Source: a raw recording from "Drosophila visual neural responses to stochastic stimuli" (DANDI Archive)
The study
The authors manipulate ion channel expression in single cell types of the Drosophila motion-detection circuit, to ask how the timing of inputs to the direction-selective T4 and T5 cells relates to the speed tuning of motion detection. Mi1 neurons are excitatory medulla inputs to T4.

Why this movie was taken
It is one of many recordings collected to compare the visual responses of Mi1 in control flies and in flies with altered ion channels. This female fly carries RNAi against the potassium channel slowpoke in Mi1. The optic lobe of the living fly is imaged by two-photon microscopy (930 nm); Mi1 expresses GCaMP6f (brighter when calcium rises). There is one grayscale fluorescence panel. The session used visual stimuli, but what was shown during this clip, and when, is not stored. The clip was not chosen for its content and covers 780 of 11577 raw frames, 4 averaged per movie frame: about 0.31 s per frame, 59.69 s in all, assuming 13 Hz (a series header says 3 Hz, taken to be an error). Averaging blurs faster changes. Frames appear already motion-corrected, which can leave jumps or black margins; contrast is fixed, with light smoothing. Stripes or uniform flicker are probably stray stimulus light. Scale and orientation are unknown.

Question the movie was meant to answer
Does calcium in the labelled Mi1 neurons change over the minute, and if so where, when and how quickly?

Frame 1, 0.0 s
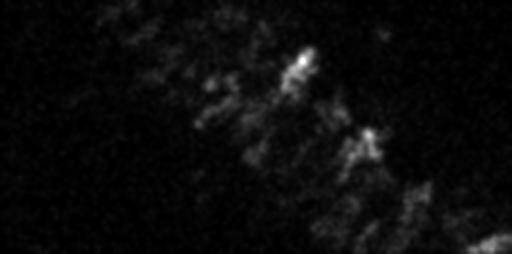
Mi1 neurons repeat once per visual column in the fly's medulla, each carrying signals from one small patch of the eye inward, with dendrites in layers M1 and M5 and output in M9–10 (PMC6845231). From other work, activating the lamina cell L1 lowers Mi1 calcium (PMC6079023). A local brightening silences L1, so Mi1 depolarises, calcium enters, and Mi1 releases acetylcholine onto T4 dendrites. Glutamate-gated chloride channels are needed for this across the circuit, but Mi1 resists losing its own, and GABA receptors contribute (PMC6845231). T4 compares such inputs in time, so the speed of Mi1's voltage response matters for motion tuning. Slowpoke is a calcium-activated potassium channel that normally helps repolarise the membrane. Knocking it down probably alters how Mi1 responses rise and decay, though this clip has no control fly beside it.

The arbors show a row of separate, branched tufts running obliquely across the neuropil, consistent with neighbouring columns cut through one or more layers. Two tufts are much brighter than those around them, each with a compact bright spot leading into finer branches, and another is cut off at the field's edge; others are barely above background. Those bright cells may hold more calcium now, but one frame cannot separate that from more GCaMP6f or a better position in the focal plane. Changes within the same tuft over time will be the test.

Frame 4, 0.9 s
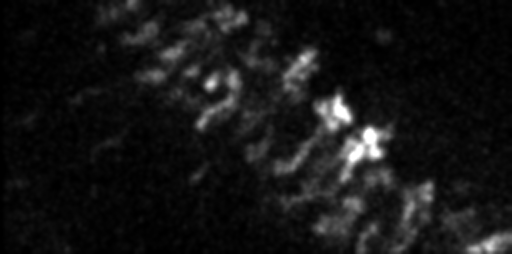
Calcium is now rising in many Mi1 neurons at once, though unequally. The already bright lower tuft and its dim neighbour climb in every frame, and by 0.9 s both contain patches at the top of the display range, so their true peaks may be higher. The neurite leading away from that neighbour also emerges, so the signal spans tuft and connecting process. Columns farther along the row brighten mostly in the last 0.3 s, while the other initially bright tuft dims, arguing against uniform stray light. Outlines stay in place, making a calcium change more likely than a focus shift.

Many columns probably share a local brightening that relieves L1 inhibition and opens Mi1's voltage-gated calcium channels. GCaMP6f can rise faster than this, so the slow climb probably reflects continuing drive or calcium accumulation. Weaker slowpoke repolarisation could prolong it, but that is untested here. The dimming cell may be viewing a different stimulus patch.

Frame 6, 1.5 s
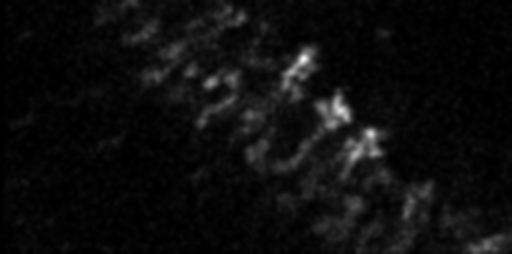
Calcium is now falling in most of the Mi1 neurons that had risen together. The two brightest neighbours lose some of their saturated area by 1.2 s and have none left at 1.5 s, while the columns on either side fade mainly in the last 0.3 s. The tuft that dimmed during the earlier rise does the opposite: it loses almost another third by 1.2 s, then brightens at 1.5 s, along with two small patches deeper in the neuropil that may belong to the same column. Opposite changes in fixed outlines make a focus shift or stray light a poor explanation, and fit columns viewing different stimulus patches.

Local darkening probably lets L1 inhibit Mi1 again, closing Mi1's calcium channels while pumps clear calcium. Mi1 with slowpoke knocked down can therefore lose about half of its signal within about 0.6 s, but saturation and GCaMP6f's own decay hide how fast the membrane repolarises.

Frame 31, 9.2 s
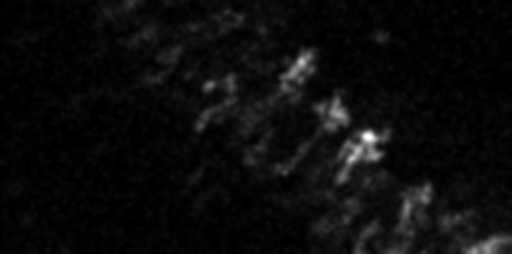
Mi1 neurons in different columns keep raising and lowering their calcium, partly together and partly on separate schedules, rather than settling after the first response. The upper tuft peaks near 2.8 s as the lowest reaches a low. The lowest then nearly doubles in one 0.3 s step at 3.1 s, and further pulses follow at 4.0–4.6 s and 5.2–5.5 s, when the middle tuft and columns farther up the row join it while the upper tuft stays lower. All of them then drain together to a shared low at 6.2–6.5 s. By 6.8 s the upper, lowest and edge tufts have recovered well ahead of the middle one and the upper-end columns, which stay dim. At 9.2 s the middle tuft dims again, but the lowest holds up, so even adjacent columns separate.

The middle tuft and its neurite rise and fall together, consistent with depolarisation spreading along one cell. The deeper patches also brighten with the upper tuft at 2.8 s, modestly supporting a shared column. Changing local contrast probably drives L1 to inhibit and release each Mi1 in turn, though spontaneous activity remains possible. Slowpoke knockdown clearly leaves repeated recovery intact; whether it slows recovery remains untested.

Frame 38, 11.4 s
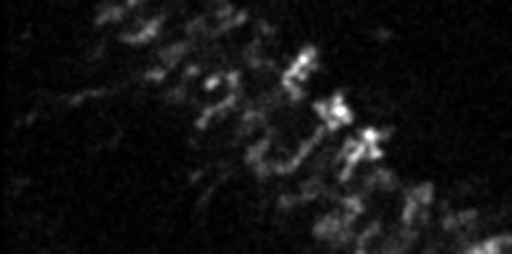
Calcium falls in most of the bright Mi1 neurons, then returns as a near-synchronous rise across many columns. The upper and middle tufts reach a low near 10.5 s. The upper tuft recovers first, more than doubling by 11.1 s, and columns at the upper end climb steadily from 10.5 s, while the lowest keeps fading over almost 2 s. Within the next 0.3 s the middle tuft jumps to the top of the display range, the lowest rebounds, and columns toward the lower end brighten. The middle cell's neurite doubles with its tuft and curves to a small swelling, probably another of its arbors, while the two deeper patches beside it gain only modestly. A thin process far inward brightens in step with the upper-end columns, so it is possibly a Mi1 axon from there.

The upper tuft does not climb further at 11.4 s, which argues against uniform stray light. A shared brightening probably releases many Mi1 cells from L1 inhibition. The lowest cell's slow fall and abrupt rise would fit weaker slowpoke repolarisation, but also slow indicator decay or gradually waning drive.

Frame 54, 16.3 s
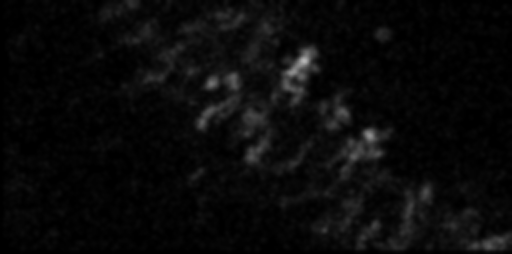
Calcium in the Mi1 row now rises and falls in repeated, largely shared waves. Most columns are dimmer by 12.3 s, recover fully by 13.2 s, are low again at 14.8 s, rebound at 15.1 s, then fall steeply after 15.7 s. Columns still weight these swings differently: the upper tuft holds up at 13.8 s while the middle fades, and at 14.2–14.5 s the lowest saturates while the upper one dims. In the final fall, the lowest tuft drops from display saturation to dim within 0.6 s, losing about two-thirds of its signal, while the upper tuft loses only about a third and a few inner columns somewhat less than the lowest. A small round profile outside the row hardly changes, arguing against a global loss of signal.

Alternating local brightening and darkening probably drives this through L1. Such rapid clearance makes the lowest cell's earlier slow decline look more like waning drive than a fixed repolarisation defect. The deep patches hold up with the upper tuft at 13.8 s and 16.3 s while the middle cell's neurite fades more, so they probably belong at least partly to the upper column.

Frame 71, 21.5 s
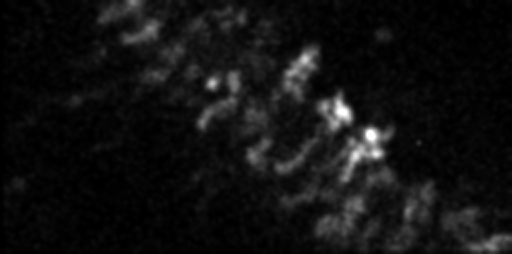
Mi1 calcium goes through several more rises, each in a different combination of columns. The middle and lowest tufts brighten moderately at 17.2 s and fade by 18.2 s. At 18.8–19.4 s the upper and then the lowest tuft rise while the middle one responds weakly. All three are low at 20.3 s, then the upper tuft, the deeper patches and inner columns recover first, at 20.6–20.9 s. By 21.5 s the middle and lowest reach the top of the display range, and columns toward both ends of the row brighten, but the upper tuft stays moderate. The lowest cell thus responds near the upper one while the middle stays weak between them, which fits differently fluctuating contrast in each column better than one edge sweeping along the row. Softer outlines at 20.6 s suggest brief movement, so the start of that recovery is less certain.

The middle cell's neurite again follows its tuft, weakly at 17.2 s and strongly at 21.5 s, so calcium probably rises along the process as depolarisation spreads. The adjacent deep patches instead peak with the upper tuft's recovery and ease by 21.5 s. With slowpoke knocked down, the middle and lowest cells still clear calcium within about a second after 17.2 s.

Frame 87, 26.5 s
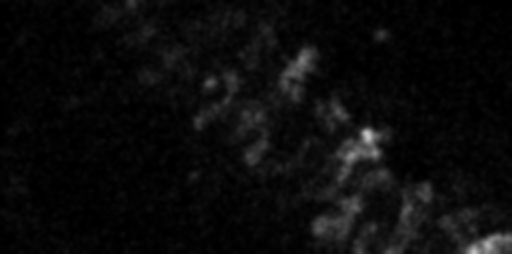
The middle and lowest Mi1 neurons hold high calcium for about 4 s, then the middle one clears it almost completely within a second. Both stay bright in every view from 21.5 to 25.5 s, with only a modest dip at 22.5 s, while the upper tuft fades by 24.0 s. By 26.5 s the middle tuft and its neurite sink nearly to background, the lowest tuft keeps a reduced signal, and columns toward the upper end of the row go dark. The edge tuft brightens meanwhile and the round profile outside the row persists, so this is not a general signal loss, though a slight shift may contribute.

Sustained or repeated local brightening probably keeps L1 inhibition off these two cells until darkening restores it. Weak slowpoke repolarisation could help hold the plateau, but the steep fall shows the middle cell can still recover quickly. The deep patch outlasts the middle cell's neurite, further favouring the upper tuft's column.

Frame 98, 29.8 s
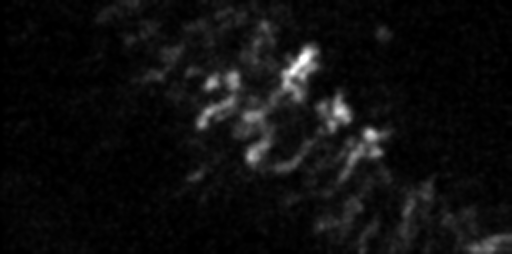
Calcium moves from one set of Mi1 columns to another. The middle cell recovers from its low, with its tuft and neurite emerging from 27.1 s, and it and the lowest tuft reach the display ceiling together at 28.0 s. Both ease, hold an intermediate level, then drop, the lowest losing half its signal in the single step to 29.2 s. At 29.5 s the upper tuft doubles in one step to the ceiling and climbs on at 29.8 s as inner columns brighten and the middle cell rebounds, but the lowest recovers only slightly and the edge tuft is dimmer than at 26.5 s. Such unequal changes argue against uniform stray light.

A thin process now links the upper tuft to the deeper patches, which brighten with it. This is the best evidence so far that they are one Mi1 cell's arbors at successive layers, although overlap is possible and the patches also rise briefly at 28.6 s with little change in the upper tuft.

Local contrast probably frees the upper column from L1 inhibition while the lowest receives less drive. The lowest cell's drop within about 0.6 s again shows that slowpoke knockdown does not prevent fast recovery.

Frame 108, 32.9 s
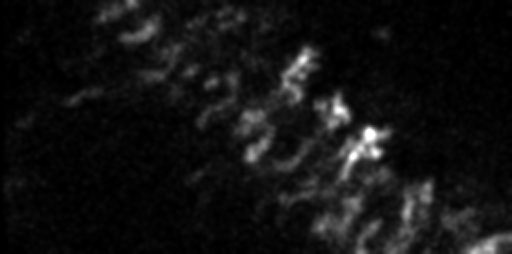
Mi1 activity shifts from the upper tuft's column and its inner neighbours toward both ends of the row. The upper tuft and its deeper patches climb to a strong peak at 30.8 s, with most of the tuft's arbor at the display ceiling, and the tuft then loses half its signal by 31.4 s while the patches fall less. They rebound at 32.0 s, when the middle tuft hits the ceiling and its neurite brightens with it. After another dip at 32.3 s, the upper tuft rises once more at 32.6 s, and the lowest tuft and its descending process reach the ceiling at 32.9 s while the upper one eases. The inner columns never regain their 30.8 s level, yet columns at the row's upper end emerge from 31.1 s, and those at the lower end strengthen at 32.9 s.

Local contrast probably relieves L1 inhibition in a new set of columns on top of a shared fluctuation. The fall from 32.0 to 32.3 s is near GCaMP6f's own decay speed and affects nearly every tuft, so slight movement may contribute. It therefore shows fast recovery less securely than the column-specific changes do. The thin process beyond the inner columns brightens with the upper-end columns and is possibly a Mi1 axon carrying calcium inward from them.

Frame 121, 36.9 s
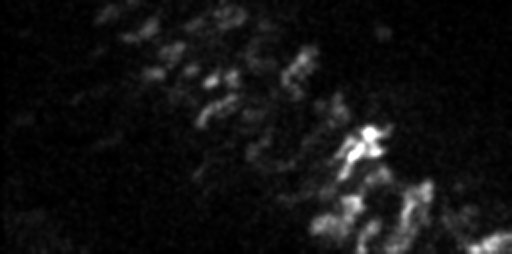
Mi1 calcium separates sharply between two neighbouring columns. The lowest tuft drops from the display ceiling by 33.5 s, climbs back to it at 34.8 s, then halves by 35.4 s. It doubles to the ceiling in one 0.3 s step at 36.0 s, partly eases, and saturates over its tuft and descending process at 36.9 s, its strongest response of this interval. The middle cell does the reverse: its tuft and curved neurite remain active to 36.0 s, then lose more than half their signal by 36.6 s. Columns toward the lower end and several inner ones brighten with the lowest cell, so the middle cell's loss is not general dimming.

Local brightening probably lifts L1 inhibition from the lowest column while darkening restores it next door. Mi1 probably has an antagonistic surround, so bright neighbours could also deepen the middle cell's fall.

The upper tuft has also fallen, from a rise at 35.7 s to nearly half by 36.9 s, and both deeper patches sink with it, which fits their assignment to the upper cell. They dim along with the middle neurite too, so this fall alone cannot separate the two owners.

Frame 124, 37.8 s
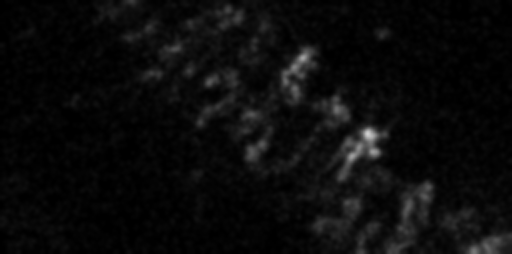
Calcium drains from the lowest Mi1 cell and its neighbours while the middle cell stays almost silent. The lowest tuft loses most of its saturated area by 37.2 s, holds briefly, then drops by 37.8 s to less than half its peak. Its compact spot stays at the display ceiling until 37.5 s, longer than its branches, but spot and branches decline in parallel, so the spot probably just began further above the ceiling. Columns toward the lower end and several inner ones dim too, but the upper tuft holds steady near its already low level, so this is not uniform signal loss.

Darkening probably restores L1 inhibition in the fading columns. The lowest cell's slower fall than at 16.3 s could reflect gradually waning drive as readily as weak slowpoke repolarisation.

The middle tuft only flickers around its low and its neurite stays faint, so it has not yet recovered. Both deeper patches brighten slightly between 37.2 and 37.8 s, together and without any matching rise in the middle neurite, which makes the middle cell an unlikely owner.

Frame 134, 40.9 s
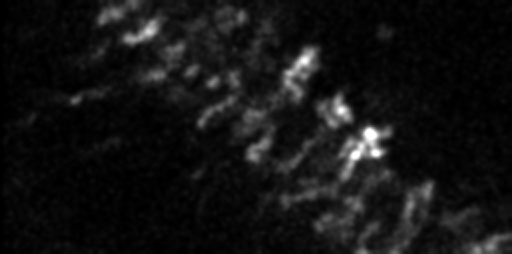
Calcium surges across much of the Mi1 row after about 3 s of low, staggered activity. The middle cell rises briefly at 38.8 s with columns toward the lower end, then fades as the upper tuft peaks at 39.1 s. Most columns reach a low at 40.0–40.3 s. The upper tuft nearly doubles first, at 40.6 s; by 40.9 s the lowest tuft saturates, the middle tuft and its neurite rebound, and columns at the upper end almost triple in one step. The round profile outside the row does not rise with them, arguing against stray light.

A shared local brightening probably lifts L1 inhibition from many columns together. Thin processes running inward emerge with the surge, in step with the upper-end columns, so calcium probably also rises in Mi1 axons heading for deeper layers, although a focus shift could sharpen them and their terminals on T4 cannot be identified here.

At 39.1 s both deep patches brighten with the upper tuft, joined to it by a faint process, while the middle tuft fades. This again makes the upper cell their likelier owner.

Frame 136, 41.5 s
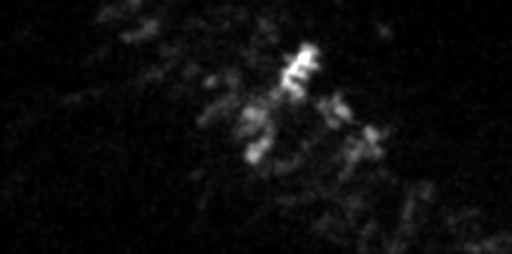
Calcium drains from most Mi1 columns within 0.6 s of the shared surge, but the upper cell keeps climbing. Its tuft brightens at 41.2 s and reaches the display ceiling along much of its comb-like arbor by 41.5 s. The lowest tuft meanwhile loses all its saturated spots and more than half its signal, and columns toward both ends of the row and the thin inward processes fade. The middle tuft drops early and then roughly holds, while its neurite loses about two-fifths of its signal. The 41.5 s view is softer, so thin processes may look weaker than they are, but blur cannot brighten the upper tuft, and such opposite changes make stray light or general signal loss unlikely.

Local darkening probably restores L1 inhibition across most columns while the upper cell's patch of the eye still supplies brightening. The lowest cell's quick fall again shows that recovery remains possible with slowpoke knocked down.

Both deep patches brighten at 41.5 s, with a faint process reaching from the upper tuft, as the middle neurite dims. This strengthens their assignment to the upper cell. They rise mainly one frame after the tuft, too short a lag to interpret confidently.

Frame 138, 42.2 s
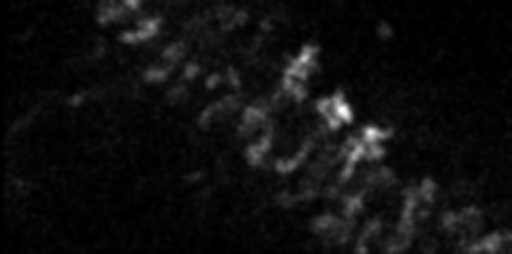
Calcium passes from the upper Mi1 cell back to its neighbours. The upper tuft loses most of its saturated area by 41.8 s and is only moderate by 42.2 s. The middle and lowest tufts regain bright cores by 41.8 s; the middle holds while the lowest then eases. Columns toward the upper end brighten over both steps, and those toward the lower end mainly in the first. Outlines sharpen at 41.8 s, so some fine-process detail may be optical, but focus alone would not dim the upper tuft as its neighbours rise.

Darkening probably restores L1 inhibition in the upper column while brightening relieves it elsewhere. The upper cell's fast decline, to less than half in 0.6 s, shows that it, too, can clear calcium promptly despite slowpoke knockdown.

Both deep patches fade with the upper tuft just as the middle neurite re-emerges, further supporting their assignment to the upper cell. The middle neurite ends in its own small swelling beside the lower patch, still brightening at 42.2 s as the patches dim, so that swelling is possibly the middle cell's own deeper arbor.

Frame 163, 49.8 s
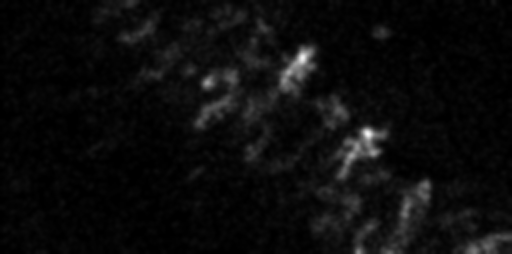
Calcium surges in the lowest and middle Mi1 cells together, then drains from both and returns to the upper one. The lowest tuft swings through lows at 42.8 and 44.3 s, then nearly triples to its strongest response so far at 45.5 s, saturating its tuft and descending process. The middle tuft falls by 43.4 s, partly recovers at 44.6 s and saturates with the lowest at 45.5 s, along with its neurite and columns at both ends of the row, while the upper tuft fades. By 46.2 s both have lost more than half their signal. The middle cell then stays near background from 47.1 to 49.8 s, but the lowest keeps an intermediate signal. The upper tuft is weakest near 47.1 s, peaks at 49.2 s and is still raised at 49.8 s, with inner columns rising too.

Local brightening probably frees the lower columns from L1 inhibition before darkening restores it there and brightening shifts to the upper column. The lowest cell may keep receiving drive; weak slowpoke repolarisation could help sustain it, but its steep fall after 45.8 s shows no obligatory slow recovery.

Both deep patches stay dim as the upper tuft recovers, although the process leading toward them brightens. My assignment of them to the upper cell is therefore less secure, unless a slight focus shift hides them.

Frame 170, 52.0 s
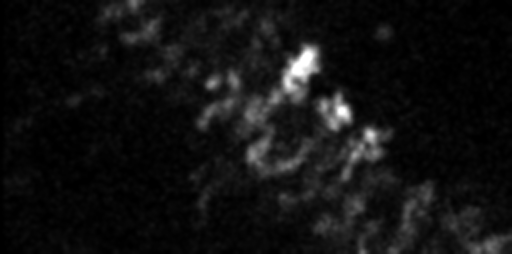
Calcium builds in steps in the middle Mi1 cell but jumps in the upper one. The middle tuft rises to a plateau by 50.5 s, then steps up again at 51.7 s and touches the display ceiling at 52.0 s, its curved neurite clearest in those last two views. The upper tuft peaks at 50.8 s, when the lowest and inner columns brighten too, falls to a lower level through 51.7 s, then doubles and saturates over much of its arbor within one 0.3 s step. The lowest tuft and the columns at the row's upper end, bright at 51.7 s, fade during that step, arguing against stray light.

Local brightening probably lifts L1 inhibition abruptly from the upper column while the middle one receives growing or repeated drive. With slowpoke knocked down, Mi1 can still raise calcium quickly, though GCaMP6f hides the voltage waveform.

At 51.7 s the middle neurite is bright while both deep patches are dim; at 52.0 s they brighten with the upper tuft, linked by a process. This restores my confidence that they belong mainly to the upper cell. The middle neurite appears to merge with the lower patch at 52.0 s, but that view is softer, so overlap is likely.

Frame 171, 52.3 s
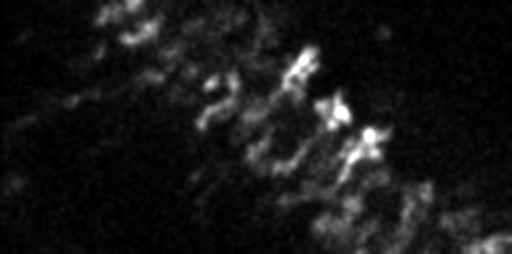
Calcium rises across most Mi1 columns within one 0.3 s step while the upper cell already loses some. The lowest tuft doubles, its compact spot and descending process reaching the display ceiling, the middle tuft's bright core enlarges, and columns toward both ends of the row brighten, those at the upper end more than doubling. The upper tuft sheds more than half of its saturated area, which argues against stray light. Outlines sharpen, so focus may exaggerate the finer processes, including the thin inward one that re-emerges with the upper-end columns, possibly a Mi1 axon from there.

A shared brightening probably lifts L1 inhibition from most columns just as the upper column's drive wanes.

Both deep patches dim only slightly with the upper tuft, while the middle neurite brightens further and ends in its own swelling beside the lower patch rather than running into it. The lowest cell's process seems to bend similarly into a faint deeper branch, perhaps its own inner arbor.

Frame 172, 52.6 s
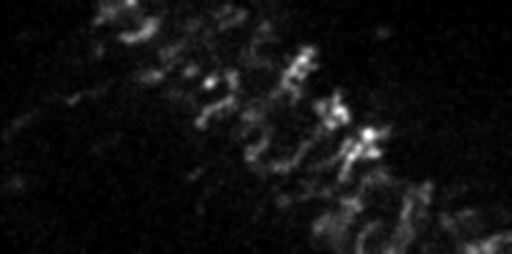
Calcium begins to drain from the three large Mi1 tufts together, only one step after the shared rise. The upper tuft loses all its remaining saturated area, the middle tuft's bright core shrinks as its curved neurite dims, and the lowest cell's descending process drops off the display ceiling. Its compact spot stays there, as it did near 37.5 s, but it loses about the same fraction of its signal as the branches, so it probably started further above the ceiling rather than clearing calcium more slowly. One inner column's compact spot stays bright instead, which argues against uniform signal loss.

Darkening probably restores L1 inhibition in most columns, so with slowpoke knocked down, the shared rise is again brief. Fine loops sharpen at the lower end of the row and around the deep patches, so a slight focus shift may exaggerate the fall.

The lowest cell's link to a deeper branch is fainter now, and a second thin process appears beside its tuft, heading toward the middle neurite. That leaves the inner arbor I suggested for it uncertain.

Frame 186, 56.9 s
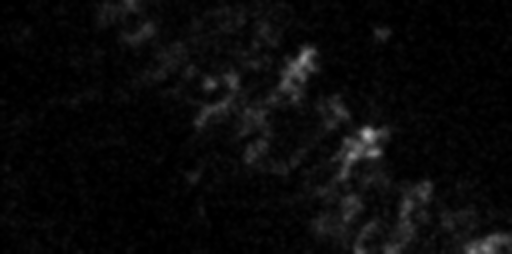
Calcium surges once more in the lowest Mi1 cell, passes through exchanges between columns, then drains from nearly the whole row. The upper tuft brightens at 53.2 s, then fades as the lowest climbs to saturate its tuft and descending process at 53.8 s, with the middle tuft and columns at both ends of the row. At 54.5 s all but the upper tuft are low. The middle cell nearly triples in the next step and stays at the display ceiling through 55.4 s with its curved neurite, alongside columns at the row's upper end and the thin inward process, possibly an axon from there. By 56.9 s the middle cell is almost at background, the lowest tuft has lost its saturation, and the upper is dim.

Local darkening probably restores L1 inhibition in most columns; the middle cell again clears calcium within about 1.5 s with slowpoke knocked down. The edge tuft is still bright at 56.3 s, and the faint round profile outside the row stays within its usual scatter, so the decline is not a general signal loss.

Both deep patches outlast the middle neurite at 56.3 s, favouring the upper cell.

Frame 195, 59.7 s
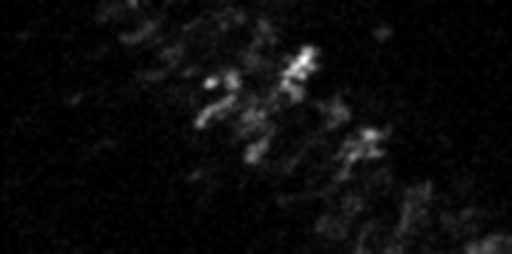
Mi1 calcium rebounds, then shifts inward along the row as the clip ends. The lowest cell and columns toward the lower end brighten first, at 57.2 s, while the upper tuft dips. By 57.8 s the upper, middle and inner columns have all risen, and the middle cell's curved neurite reappears with its tuft. After a dip, the lowest cell's compact spot regains the display ceiling at 59.1 s. By 59.7 s the lowest and edge tufts have faded as the upper and inner columns brighten, too opposite for stray light.

Changing local contrast probably still moves L1 inhibition between columns. Over the minute, calcium rose and fell repeatedly, often within a second, partly shared and partly column by column. Slowpoke knockdown permits such recovery, but whether it alters its speed needs control flies and stimulus timing.

Both deep patches stay dim at 57.8 s, strengthen by 59.1 s with the upper tuft only moderate, and ease as it brightens, so my assignment of them to the upper cell remains unproven.

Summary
Mi1 neurons repeat once per visual column. In other work, activating L1 lowers Mi1 calcium (PMC6079023); local brightening silences L1, so Mi1 depolarises, calcium enters and acetylcholine reaches T4, with both glutamate- and GABA-gated channels contributing to the response (PMC6845231). Here calcium rose across many columns by 0.9 s and was draining from most by 1.5 s as the upper cell brightened. For the rest of the minute, partly shared fluctuations mixed with column-specific ones. Shared rises came at 11.4, 40.9, 45.5 and 53.8 s, and broad lows at 6.2 and 16.3 s. The middle and lowest cells stayed high from 21.5 to 25.5 s, then the middle one fell steeply. At 36.9 s the lowest cell saturated while its middle neighbour was almost silent; at 41.5 s the upper cell climbed as most others faded. By 59.7 s the upper and inner columns were bright again and the lowest had faded. Changing local contrast probably drove this, though spontaneous activity remains possible. Slowpoke, a calcium-activated potassium channel, normally helps repolarise the membrane; despite its knockdown, calcium recovered repeatedly.

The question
The movie clearly answers whether and where calcium changes, but only partly how quickly. Tufts with stable outlines changed throughout the minute, as did connecting neurites and inner columns, with no steady loss of signal. Opposite changes at 36.9 s and 41.5 s rule out stray light or focus as the main cause. Large rises took from one 0.3 s step (upper cell, 51.7–52.0 s) to about a second; large falls took from one step (lowest cell, 45.8–46.2 s) to about 1.5 s. In a typical arbor a fluctuation was largely forgotten after about 0.6 s. Averaging, display saturation, GCaMP6f kinetics and slight movement hide the true speed, and every duration assumes 13 Hz. Comparison clips do not settle slowpoke's role: one control fly fluctuated more slowly than this one, but so did another knockdown fly, and a second control was mostly noise, all with unknown stimuli. The movie therefore cannot show a slowpoke effect or what drove the changes.

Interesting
1. Neighbouring columns share activity unequally. The middle and lowest cells usually rise and fall together (r about 0.7) yet separate sharply at 36.9 s, while the upper cell is nearly unrelated to the lowest (r about −0.1). This could reflect spatially varying contrast or antagonistic surrounds. I am confident of the pattern but not its cause. Mapping receptive fields with timed noise, then stimulating one column alone, would separate them.

2. The lowest cell's compact spot outlasts its branches at the display ceiling (37.2–37.5 and 52.6 s), but in falls that began with the spot below most of that saturation, spot and branches lost the same third of their signal per step. It therefore probably starts brighter or holds more GCaMP6f rather than clearing calcium more slowly. Confidence is moderate; unsaturated, faster imaging with a calcium-insensitive reference would test it.

3. The two deeper patches fluctuate almost as one (r about 0.98) and usually follow the upper tuft (r about 0.7), as at 29.8 and 52.0 s, but stay dim at 49.2–49.8 s as it brightens. They may be the upper Mi1 cell's arbor in a second layer with its own calcium, or belong partly to another cell or shift in focus. Confidence is low to moderate; sparse labelling with volumetric imaging would trace the cells and measure each layer together.

